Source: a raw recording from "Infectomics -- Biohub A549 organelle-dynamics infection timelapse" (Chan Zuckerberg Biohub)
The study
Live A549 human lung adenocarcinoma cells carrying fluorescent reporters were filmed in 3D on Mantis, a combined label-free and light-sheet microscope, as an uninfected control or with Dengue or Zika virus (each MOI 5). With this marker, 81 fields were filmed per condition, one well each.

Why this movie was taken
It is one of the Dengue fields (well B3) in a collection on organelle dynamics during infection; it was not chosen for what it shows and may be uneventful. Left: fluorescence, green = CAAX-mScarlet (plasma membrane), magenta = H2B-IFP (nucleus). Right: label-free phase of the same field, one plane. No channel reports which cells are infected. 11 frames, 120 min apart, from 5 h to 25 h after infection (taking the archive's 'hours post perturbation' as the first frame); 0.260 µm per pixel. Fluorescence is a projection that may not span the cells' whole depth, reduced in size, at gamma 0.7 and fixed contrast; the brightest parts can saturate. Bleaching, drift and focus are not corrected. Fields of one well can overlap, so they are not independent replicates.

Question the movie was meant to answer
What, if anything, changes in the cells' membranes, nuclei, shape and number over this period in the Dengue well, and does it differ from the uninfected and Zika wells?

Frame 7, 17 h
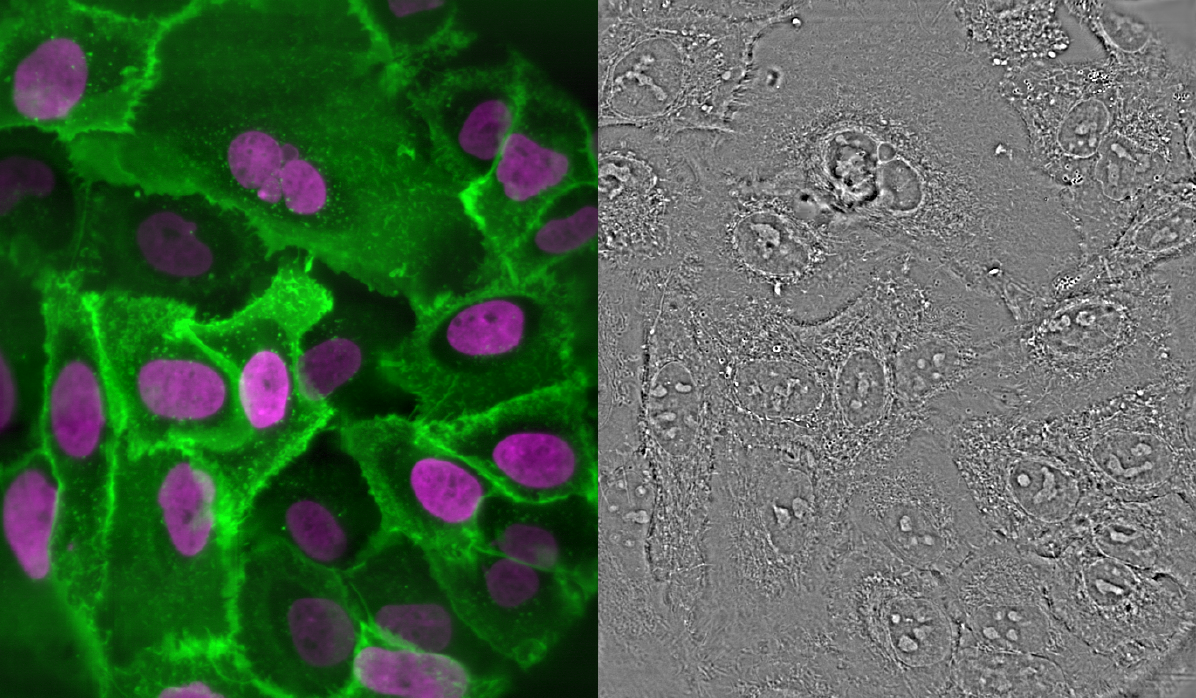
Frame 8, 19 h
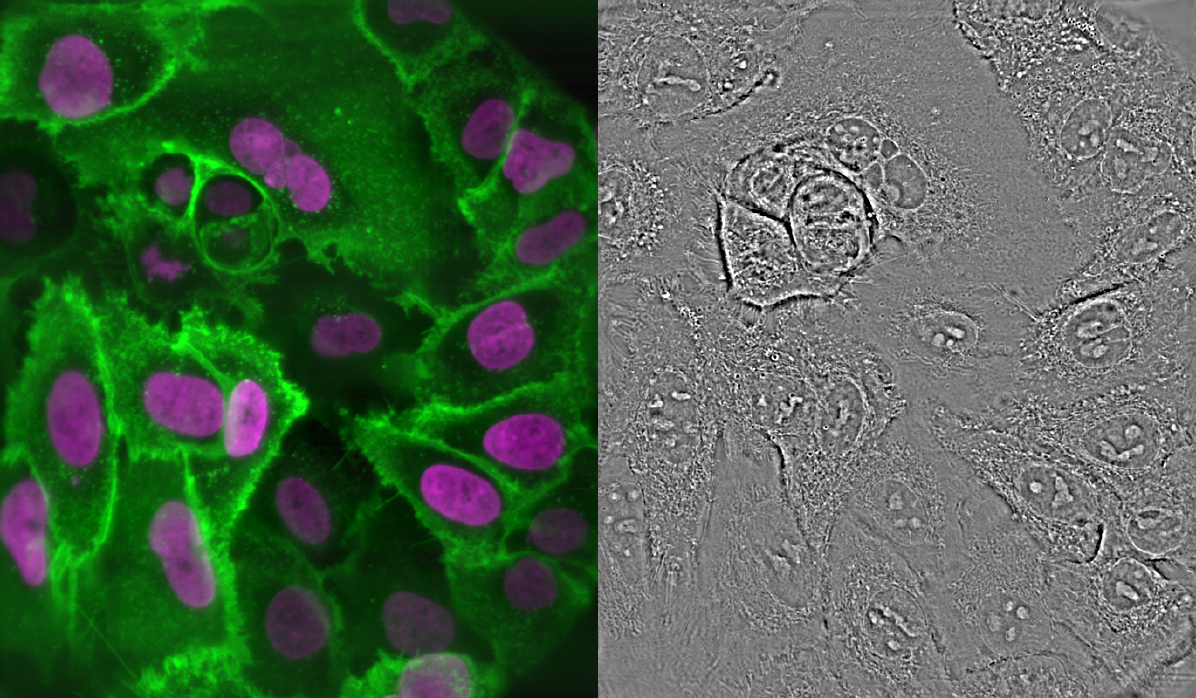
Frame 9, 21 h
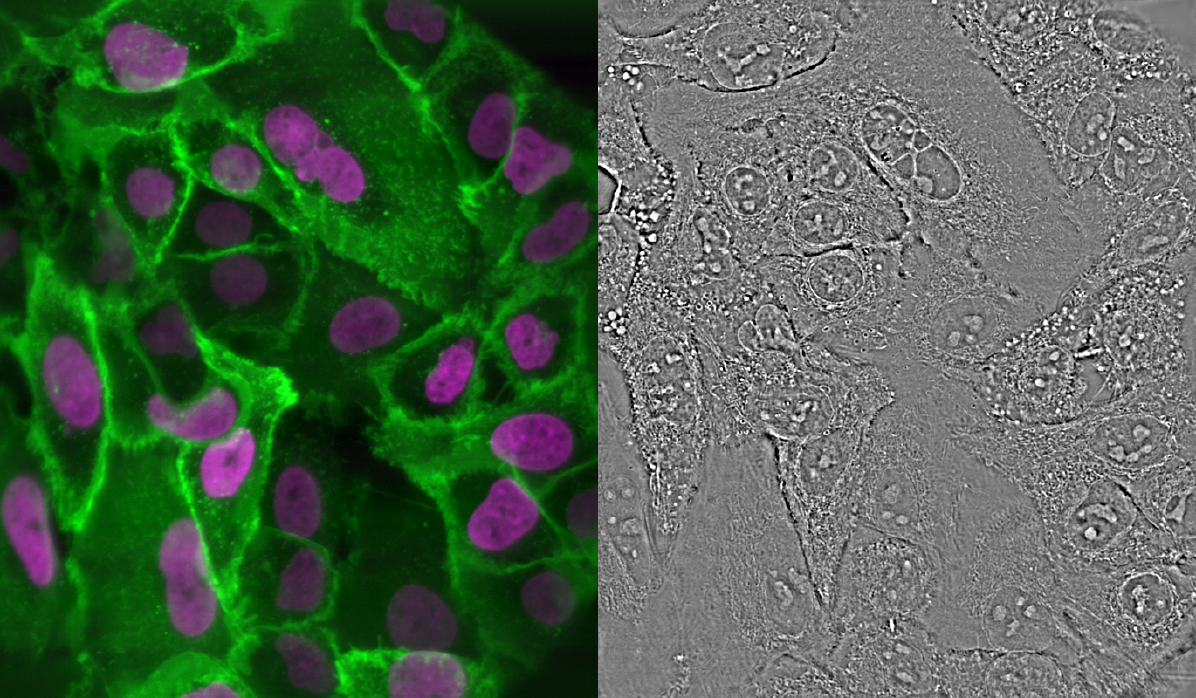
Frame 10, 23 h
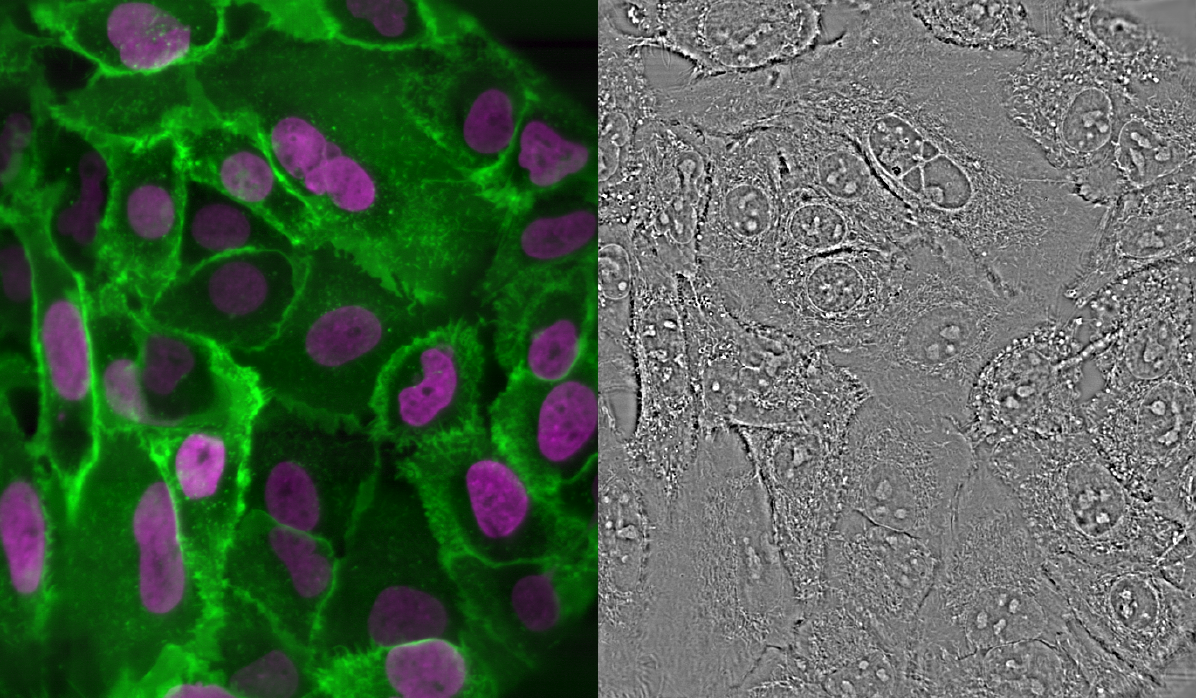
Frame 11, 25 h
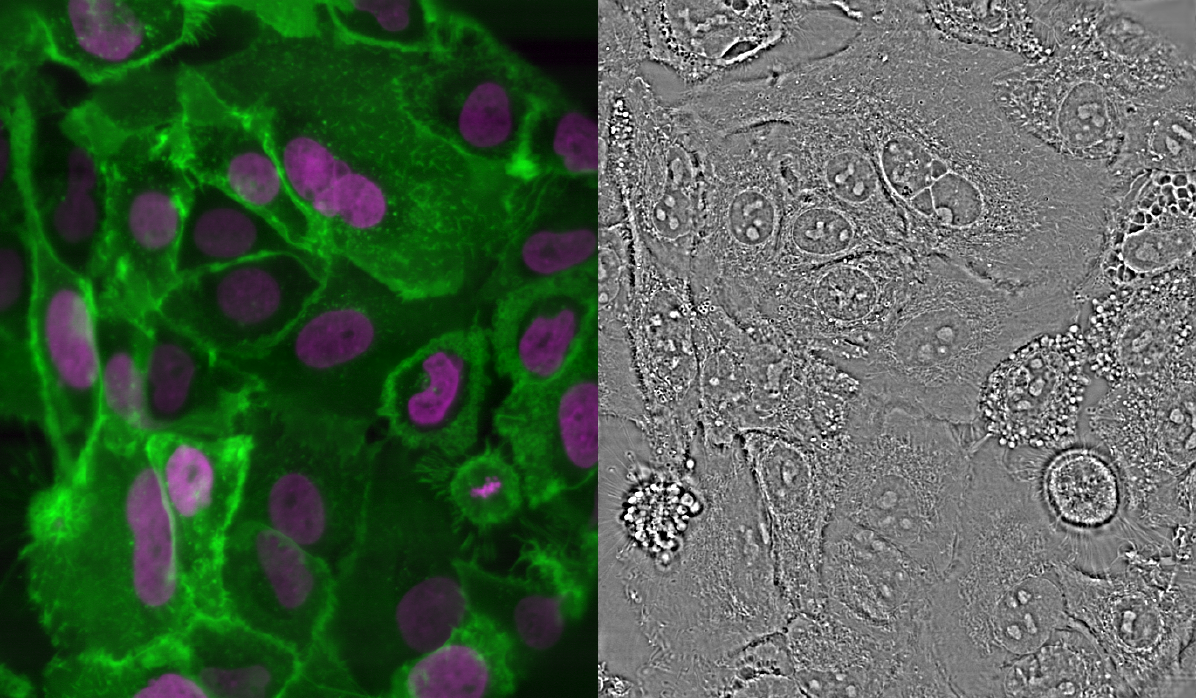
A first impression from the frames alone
Foam-like vacuoles fill one cell around an intact nucleus. At 25 h phase shows many large, closely packed clear vacuoles in one right-edge cell, and nothing comparable is visible there at 23 h. The nucleus remains smooth, so the cell is not evidently dying. Established knowledge: a related flavivirus, Zika, can drive ER-derived vacuolation, and swollen endosomes or macropinosomes look similar in phase. Inference: late viral or stress-induced swelling of an internal compartment. Onset within 2 h is not secure, because a cell at the edge could have vacuolated outside the view and then moved in. The earlier comparison found similar cells in another dengue field and the Zika field but not in three uninfected fields, so this is the best candidate condition difference, from very few fields.

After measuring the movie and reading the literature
Two dengue-well cells fill with clear bubbles
In one of three dengue-well views, two cells filled with clear, fluid-looking bubbles between 23 and 25 hours while still flat with unfragmented nuclei, but two cells are too few to show that dengue virus caused it.

The tests that would show cause could not be run: there is no infection reporter, no organelle reporter, and one well per condition. What follows is an observation on two cells.

What is seen. At 25 h a flat cell at the right edge has the visible cytoplasm packed with clear, thin-walled compartments, median 1.9 µm across, around a smooth nucleus. They are darker than cytoplasm in phase, so probably fluid, unlike the bright granules of the cell below. The first reader feared the cell had drifted in. The same nucleus is in view at 21 and 23 h with ordinary cytoplasm around it, and its texture stays in focus, so for the visible part onset lies between 23 and 25 h. A second cell, at the top edge and missed earlier, gains vacuoles in the same interval. No CAAX lining is seen in either, but the green image is a projection, the correlation is slightly positive (0.10), and there was no positive control.

How often. Two cells, in one of three Dengue fields: 2 of 57 segmented nuclei at 25 h against 0 of 51 in two uninfected fields (cells scored by eye in checks, not blind). That is no demonstrated difference. The one Zika field has a clearly vacuolated cell from 21 h and other possible ones, with larger, more angular spaces, some of which could be gaps between cells.

What went against it. Two other Dengue fields lack foam. The dark-fraction measure scores another cell in the same frame as high (0.188 against 0.191), and the whole field darkens and coarsens late. The compartment count finds both cells (13 and 6) but also scores 6-7 in a foam-free Dengue field and misses much of the Zika change. Single-plane phase and cropping at the edge could hide earlier vacuoles.

What it means. ER-derived, paraptosis-like vacuolation is described for Zika, and Dengue-associated vacuolation for blood phagocytes. The nearest paper opened, on Zika-infected myoblasts, shows the same kind of change in another virus and cell type. What is left as new is only the live onset in two cells of a Dengue-exposed A549 well. Flavivirus-associated swelling of an internal compartment is my best reading, 45%; endolysosomal swelling and infection-independent vacuolation follow at 25% each.

Verdict. The observation is confirmed and its timing firmer than first claimed; the viral interpretation is plausible and untested. Next: blind scoring of all 81 fields per condition, then ER and endolysosomal reporters with viral antigen staining.

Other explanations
(1) Swollen endolysosomes or macropinosomes (methuosis-like), viral or not, about 25%. For: fluid-looking compartments fit; an abstract reports such vacuolation in drug-treated A549 cells (PMC9267113). Against: no CAAX lining seen, but the projection could hide it, macropinosomes may lose CAAX, and the correlation is weakly positive, so not excluded.
(2) Infection-independent vacuolation (well, medium, phototoxicity, crowding), about 25%. For: one well per condition, the small counts, and an isolated vacuole in uninfected 002008. Against: no packed foam in 51 uninfected nuclei segmented at 25 h.
(3) Early osmotic or necrotic swelling of a dying cell, about 5%. For: field-wide granularity and dying cells increase late; H2B CV rises. Against: cells flat, nucleoli visible. The movie ends at 25 h.
(4) Artefact of focus, single-plane sampling or entry from outside, about 2% for cell 1, higher for cell 2. Against: nucleus in focus and in view throughout 21-25 h.
(5) Lipid droplets: very unlikely, since the compartments are darker than cytoplasm, unlike the bright granules next door.

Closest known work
Nearest opened: PMC7508361 (passages). Zika-infected human myoblasts with paraptosis-like vacuolation and a less dense ER lumen; says generality is unclear. Same kind of change; differs in virus and cell type, with electron microscopy and infection known.
PMC6971992 (opened, passages): review; time-lapse and electron microscopy showed ER-derived vacuoles in Zika-infected cells. Differs: Zika, ER origin identified.
PMC8121593 (opened, passages): Dengue-exposed whole blood, vacuolated mononuclear cells 82.5% against 24.1% mock at 24 h, linked to TNF-alpha. Same virus and time; differs: blood phagocytes, very high frequency.
PMC5470047 (Monel 2017): tried, not in the open collection; known only through papers citing it.
PMC9267113: abstract only; drug-induced vacuolation in A549, no virus.
Left as new: only a live view of the onset, under 2 h, in two cells of a Dengue-exposed A549 well, infection unproven.

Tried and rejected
Dark-blob detector: did not discriminate; debris and edges score as high. Perinuclear dark fraction: does not separate the foam cell (0.191) from another cell in the same frame (0.188). Walled-compartment count: finds cell 1 (13) and cell 2 (6), but gives 8 for cell 1's neighbour, which I attribute to spill-over; scores 6 and 7 in Dengue 006004 with no foam seen by eye, probably debris, not verified cell by cell; reaches 5 in uninfected 005006; and catches few of the Zika spaces, so its zero (6 or more: 0 of 22 uninfected frames) is supportive only. The comparison between conditions therefore rests on unblinded inspection.
Projection or excerpting: phase is one plane, so vacuoles outside it at 23 h could be missed; against this, the nucleus stays in focus and the foam surrounds it. Both cells are cut by the frame, so earlier vacuoles outside view are possible. Fixed contrast applies to every frame and cannot create the change. The projected CAAX image could hide vacuole lining.
Five movies opened; a sixth, uninfected 001000, was refused. A directory listing showed further decoded folders; I did not read them. Dengue 000000 and 001007 are unchecked, so the first reader's 'similar cells in another dengue field' is neither reproduced nor refuted.

